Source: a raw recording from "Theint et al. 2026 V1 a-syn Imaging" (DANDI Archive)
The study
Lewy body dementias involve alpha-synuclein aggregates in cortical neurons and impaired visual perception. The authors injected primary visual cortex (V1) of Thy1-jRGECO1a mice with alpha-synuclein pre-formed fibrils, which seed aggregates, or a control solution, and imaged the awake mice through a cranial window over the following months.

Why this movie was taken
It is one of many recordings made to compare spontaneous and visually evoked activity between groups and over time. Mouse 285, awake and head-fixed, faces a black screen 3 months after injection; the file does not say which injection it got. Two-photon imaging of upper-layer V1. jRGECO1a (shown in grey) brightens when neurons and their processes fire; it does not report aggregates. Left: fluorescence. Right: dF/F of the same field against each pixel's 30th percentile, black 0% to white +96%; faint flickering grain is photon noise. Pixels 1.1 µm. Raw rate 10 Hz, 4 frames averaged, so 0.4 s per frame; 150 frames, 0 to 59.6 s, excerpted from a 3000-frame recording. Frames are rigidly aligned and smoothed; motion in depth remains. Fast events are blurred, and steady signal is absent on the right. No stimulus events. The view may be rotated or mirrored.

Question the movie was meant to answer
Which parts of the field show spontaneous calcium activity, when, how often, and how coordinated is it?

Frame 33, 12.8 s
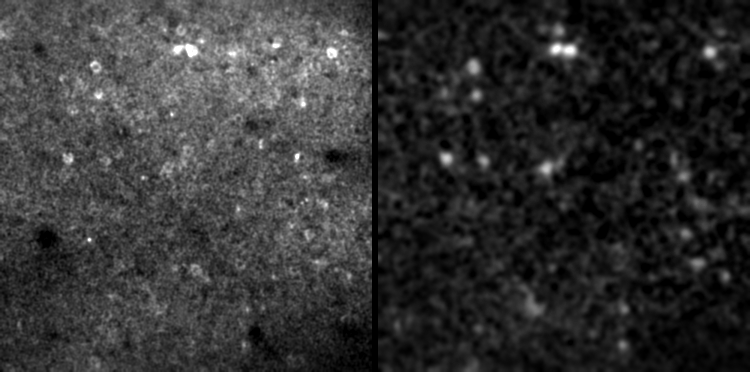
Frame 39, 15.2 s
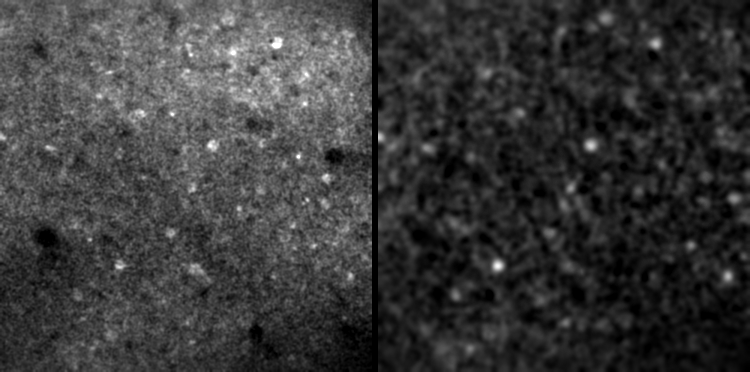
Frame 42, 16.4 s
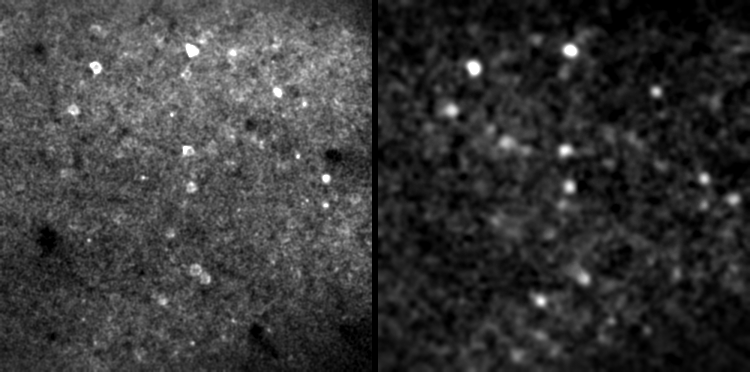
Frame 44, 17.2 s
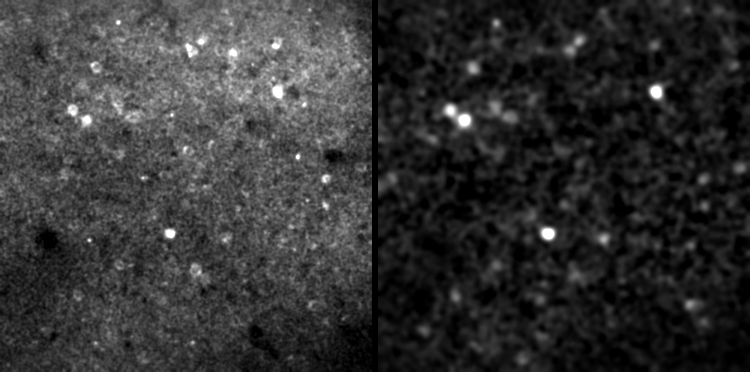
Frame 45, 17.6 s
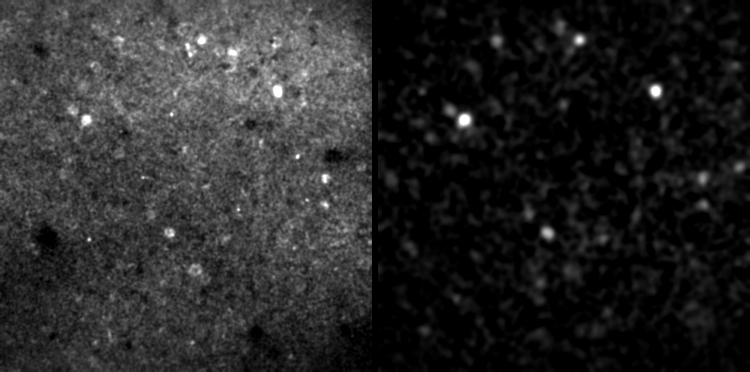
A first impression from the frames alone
Two distant sites hand activity to an immediate neighbour at the same moment. Seen: at one site a neuron is strong at 16.4-16.8 s, its immediate neighbour appears at 17.2 s, and by 17.6 s the neighbour is strong and the first is weak. At the other site a member of the touching pair is strong at 16.4-16.8 s, a close third cell lights at 16.8 s, and by 17.6 s only that cell is clearly active. The notes treat the adjacent pair as independent offsets and do not report the parallel handover. Inference: nearby neurons may excite or release one another as the earlier cell adapts. The rival reading matters: a small depth or lateral shift during a strong ensemble would swap neighbours at several sites at once.

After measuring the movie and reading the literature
Two neighbour "handovers" look like staggered ordinary firing
In two places in a mouse's visual cortex a nerve cell faded while a close neighbour became or stayed bright, but over five movies such sequences between neighbours were not clearly more common than chance, so nothing shows that one cell passed activity to the other.

The test that would settle a focus shift, a z-stack with the unaveraged 10 Hz frames, could not be run, and the source paper could not be opened.

During a burst of spontaneous firing at 16-18 s, one cell body fades at each of two places while a close neighbour is bright. At site A this is as described: the second soma, about 18 µm away, jumps one frame after the first peaks and outlasts it. At site B the third cell is already strong when the first peaks, then stays on, flickers and returns, so this is overlap and not a swap. Follower onsets differ by 0.4 s. Among 8 events ending at that time that had a close neighbour, 2 show a handover and 6 do not.

The image did not move sideways. Quiet structure and steady spots stay broadly the same and both cells of site A are visible together, but my depth measures are insensitive to defocus and had no positive control.

Do neighbours follow neighbours? In the main movie there were 24 near handovers against 18.1 expected from shuffled positions (p=0.14), and none of four other movies, two from the same mouse, showed an excess. Distant coincidences occur in 91% of shuffles. Two near handovers within this burst arise in 24% of shuffles; the three actually present arise in 7%, or 1% at a stricter threshold that counts site B twice.

Some measurements go against this ordinary reading. Site A followed in only 1 of 7 events, but site B's third cell started shortly after the first in 3 of 5, against 0.60 expected (p=0.020, chosen after the fact). In this movie 4 of 140 near ordered pairs followed at least three times (null 0.55, p=0.003), although two of those are one pair in both directions; pooled over five movies it is 13 against 8.8 (p=0.13), with no excess in 0 of 4 others being positive. Strict and loose thresholds also gave a weak near excess. Shared local input could produce this, and 60 s is too short to tell.

What is seen is timing alone. Excitation, release or adaptation was not tested. Stimulation work in mouse V1 finds that single neurons rarely recruit neighbours (PMC5911487), and spontaneous coactive ensembles there are known (PMC8376248). Averaging to 0.4 s blurs fine order but cannot create the sequence. My conclusion, for these two sites, is ordinary staggered participation in a burst, with a small open possibility that site B is a locally linked pair.

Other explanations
1. SHARED LOCAL INPUT or a locally linked pair (site B or a few pairs of this field). About 14%. For: B's 3 of 5 and the main-movie excess above. Against: 0 of 4 other movies show it; the excess sits at 15-25 µm (ratio 1.15-1.31, p about 0.08) and not at 9-15 µm (1.03-1.05), where site B lies.
2. DEPTH OR LATERAL SHIFT. About 5%. The decisive test, a z-stack with raw 10 Hz frames, could not be run. Lateral: whole-frame shifts within 0.4 px and quadrants within 0.5 px, so not the cause. Depth: quiet-pixel correlation with the median image is 0.735-0.743 in frames 42-46 against 0.745±0.009; steadiest spots mostly within 2 SD (one reaches 2.3); local residuals before and after do not differ from null; both cells of A are visible together at frame 44. Weaknesses: no positive control in depth; blur raised rather than lowered the score (0.738 to 0.784), so it is insensitive to defocus; local correlation near site A was low at frames 40-43 (z -0.8 to -2.1); a component peaks at frames 40-42, though its map is mostly discrete somata and it follows mean brightness (r=0.64). PMC7318612 states that somata change little for a few microns of z motion.
3. DIRECT EXCITATION OR RELEASE. About 3%, untested (no perturbation). Against: A 1 of 7; single-cell driving in mouse V1 recruits under 0.75% of cells (PMC5911487). For: B 3 of 5.
4. Optical bleed between cells: unlikely; separate soma peaks, A2 silent at A1's onset.

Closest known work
Nearest: PMC5911487 (opened at passages): mouse V1 L2/3, awake and lightly anaesthetised, single-neuron stimulation recruits under 0.75% of cells within about 200 µm. Same tissue and neighbour question; driven bursts, not spontaneous sequences. Left as new: nothing established, only an untested hint for one pair.
PMC8376248 (opened at passages): coactive ensembles in spontaneous activity of awake mouse V1, matching the burst; no neighbour order in passages read.
PMC10774145 (opened at passages): V1 ensemble photostimulation activates cells within 30 µm and suppresses further ones; same scale, but driven.
PMC7318612 (opened at passages): z-motion artefacts in awake two-photon imaging.
PMC6181368 (opened at passages): Thy1-jRGECO1a half-decay 110-180 ms.
PMC4725109 (opened at passages): cat V1 correlations against distance, nearest electrodes 400 µm, so not this scale.
PMC6658836 (not opened; title and abstract opening): absence of repetitive correlation patterns between adjacent neurons in rat S1.

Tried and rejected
Lateral motion: excluded. Depth: unlikely, not excluded. Same-frame neighbour synchrony: not above null in any of 5 movies (main 22 vs 16.7, p=0.23). Thresholds z>4, 5, 7 and distance bins: weak and inconsistent excess. Lag-only following and repeat-pair tests added on rechecking; they corrected my first statement that neither pair repeats its order: A does not, B partly does.
Raw-data processing: averaging 4 frames blurs order below 0.4 s but cannot make two separate somata light in turn; rigid alignment cannot swap somata 13-18 µm apart; the single plane leaves depth motion open; the 60 s excerpt leaves 5-7 leader events per pair, too few to settle repeats. The first reader's order was read from sampled stills with frame 45 as the last, which hid site B's overlap and later return.
Other limits: detected ROIs include some bright processes; near pairs share ROIs and are not independent. One script failed on a parameter name and was rerun.

